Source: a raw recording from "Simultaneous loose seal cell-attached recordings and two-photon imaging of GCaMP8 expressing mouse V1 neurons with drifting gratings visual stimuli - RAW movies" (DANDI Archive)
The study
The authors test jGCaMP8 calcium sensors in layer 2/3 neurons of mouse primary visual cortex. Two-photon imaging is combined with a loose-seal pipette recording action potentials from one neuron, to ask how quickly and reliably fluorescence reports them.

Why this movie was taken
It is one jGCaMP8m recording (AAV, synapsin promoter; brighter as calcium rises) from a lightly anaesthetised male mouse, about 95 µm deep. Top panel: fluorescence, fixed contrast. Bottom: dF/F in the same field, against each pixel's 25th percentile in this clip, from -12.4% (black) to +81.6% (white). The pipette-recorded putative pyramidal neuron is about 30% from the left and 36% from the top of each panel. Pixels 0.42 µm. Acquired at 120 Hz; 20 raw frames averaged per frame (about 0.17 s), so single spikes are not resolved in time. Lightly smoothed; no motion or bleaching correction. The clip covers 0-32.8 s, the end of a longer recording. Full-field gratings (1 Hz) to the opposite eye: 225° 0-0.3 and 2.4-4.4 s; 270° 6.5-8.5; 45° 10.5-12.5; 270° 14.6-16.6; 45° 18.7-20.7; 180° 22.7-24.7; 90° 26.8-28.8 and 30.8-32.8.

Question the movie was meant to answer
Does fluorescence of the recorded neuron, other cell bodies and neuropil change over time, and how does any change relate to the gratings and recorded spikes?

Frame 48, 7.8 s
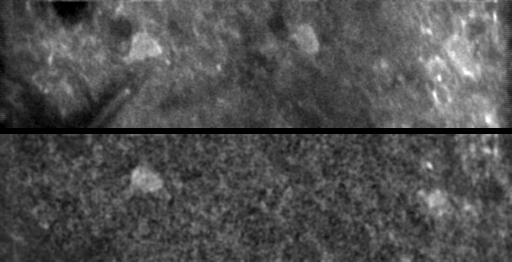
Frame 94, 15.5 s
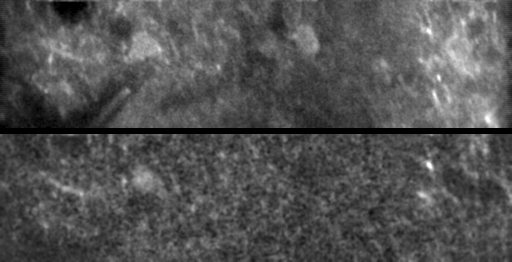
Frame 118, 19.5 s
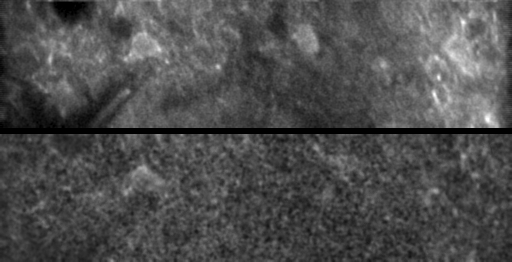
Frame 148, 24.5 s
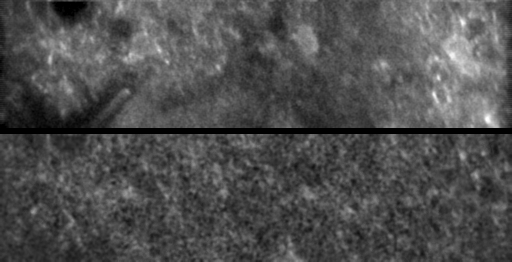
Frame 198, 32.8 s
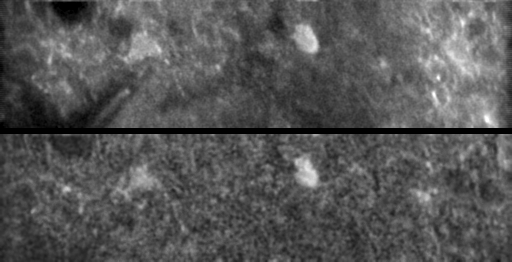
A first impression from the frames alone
A recurring pair of fine processes lights when gratings are off and the surrounding neuropil is quiet. Seen: the same vertical segment and compact patch are raised together at 18.6, 21.5, 22.5 and 29.0 s, all in blanks, while neuropil is low and nearby somata are mostly quiet. Neither stands out in the sampled grating frames between (19.5, 19.6, 20.5, 23.3, 24.3 s). Other thin segments join on some occasions (21.5 and 22.5 s). The notes treat such flashes as isolated spontaneous events, but the repeated pairing suggests either one neuron crossing the plane twice or a group of processes active in a quiet network state. Known: some visual neurons are suppressed by contrast or fire more without a stimulus. Inference: these may be processes of such a cell, or inputs released from grating-driven inhibition. A small axial shift recurring in blanks could also bring the same processes into focus together, and raised neuropil may hide them during gratings.

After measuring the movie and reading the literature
Two thin branches flash together, gratings or not
Two short pieces of nerve-cell branch about 25 micrometres apart flashed together 15 times in 33 seconds, probably because they belong to one cell, and 5 of those flashes came while the visual stimulus was on, so they are not a signal seen only between stimuli.

Two things speak against the finding as written: 5 of the pair's 15 flashes occur during gratings, and the other segments named do not belong with it. Axial position, cell morphology and the full recording could not be tested.

At the right of this visual-cortex field a vertical neurite segment near the upper edge and a compact patch about 25 um away brighten together. The first reader saw this at 18.6, 21.5, 22.5 and 29.0 s, in blanks.

The pairing is real. Every one of 15 segment transients has a patch transient within one frame, against 3.5 expected by chance; one of 16 patch transients is unmatched, and at a stricter threshold two segment transients are. The traces correlate at 0.92, or 0.89 without the reported frames, and nothing else in the field shares the train. Among 66 transient sites it is the only such separated pair outside one soma; five other movies gave none. Image shift and local pattern do not change at the flashes.

The blank-only reading fails. Flashes at 2.5, 7.8, 15.8, 27.8 and 31.6 s fall in gratings and can be seen by eye, and they occur at neuropil levels from the 7th to the 91st percentile. A milder preference is unresolved: 10 of 15 in blanks gives p=0.30 (binomial) and 0.10 (interval shuffle), but 0.005-0.035 by circular shift at 0-0.1 s delay and 0.83 at 0.2 s, where the split is 8 in gratings to 7 in blanks. The periodic stimulus leaves about 24 distinct shifts, so the small values are optimistic. Four of eight offsets are followed by a flash within 0.2 s, but the window before onset scores equally, which an offset response does not explain.

The best explanation, inferred at about 88%, is one neuron whose soma lies outside the plane or field and which crosses the plane twice. Tested somata, including the recorded one, do not share the train (|r|<=0.12). Dendrite or axon is not established. Averaging 20 raw frames blurs timing within 0.17 s and could merge bursts, but cannot by itself match 15 of 15.

This is expected. In V1 layer 5 tufts, branches of one neuron correlate at 0.92 and remain so in darkness and during gratings (PMC6974354); grouping separate fragments by correlation is routine (PMC12121936). No passage read in the source paper reports this pair. What remains is only a lead for the full recording: does this cell favour blanks or grating transitions?

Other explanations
Origin and tuning are separate questions, so percentages overlap.
1) Cell with a partial preference for blanks: 10 of 15 in blanks; for, circular-shift p 0.005-0.035 at 0-0.1 s lag; against, binomial p=0.30, interval-shuffle p=0.10, 7 of 15 at 0.2 s lag. About 12%.
2) Offset-responsive cell: a joint transient within 0.2 s of 4 of 8 offsets (0.11-0.17 s after); circular-shift p=0.026, but window picked afterwards among eight; the window before grating onset gave the same p=0.026, which an offset response cannot explain. About 8%.
3) Quiet-network group of several cells: accompanying segments do not share the train (r -0.03 to 0.23), and events occur at neuropil percentiles 7-91. About 3%.
4) Axial shift bringing processes into focus: no other structure brightens with them and the local template is unchanged (z=0.56), but axial position was not measured. About 2%.
5) Two neurons locked by shared input: about 10%; not excluded without morphology.

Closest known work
PMC6974354 (opened by passages), the nearest: V1 layer 5 apical tufts, awake mice, 120 Hz imaging; branches of one neuron correlate at r=0.92, and r>=0.92 in darkness and during drifting gratings. Same: separated branches flashing together in and out of gratings, near-identical r. Different: sparse labelling and reconstruction proved single-cell identity there; awake; GCaMP6. Nothing in our pair is left as new beyond the lightly anaesthetised state and the sensor.
PMC12121936 (opened by passages): groups disconnected axon ROIs by high correlation (r=0.8 threshold) in hippocampus; same logic, different tissue.
PMC6664352 (opened by passages): review of axonal and dendritic calcium, including backpropagating spikes in anaesthetised visual cortex layer 2/3 dendrites.
PMC6098074 (opened by passages): calretinin cells; passages read concern surround suppression, not blank-preferring activity.
PMC7591255 (abstract only): VIP neurons in V1 suppressed by some directions and contrasts; a precedent if blank preference were real.

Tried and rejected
Blank-only activity (5 of 15 in gratings). Recruitment of other segments (uncorrelated). x, y or local image change at events (z -0.98 to 0.56). Link to tested somata (|r|<=0.12). General blank excess of transient sites (main 129 grating vs 97 blank; no consistent bias in five others). Partial blank preference and offset locking: neither rejected nor established, as p ranges from 0.005 to 0.83 with test and lag. Source: the AVI averages 20 raw frames (0.17 s), which can merge bursts and blurs timing relative to stimulus edges; it could make two events of one frame look simultaneous but could not by itself pair 15 of 15. The 32.8 s excerpt limits the grating comparison to about eight cycles, and single-plane imaging hides any connection between the two pieces.

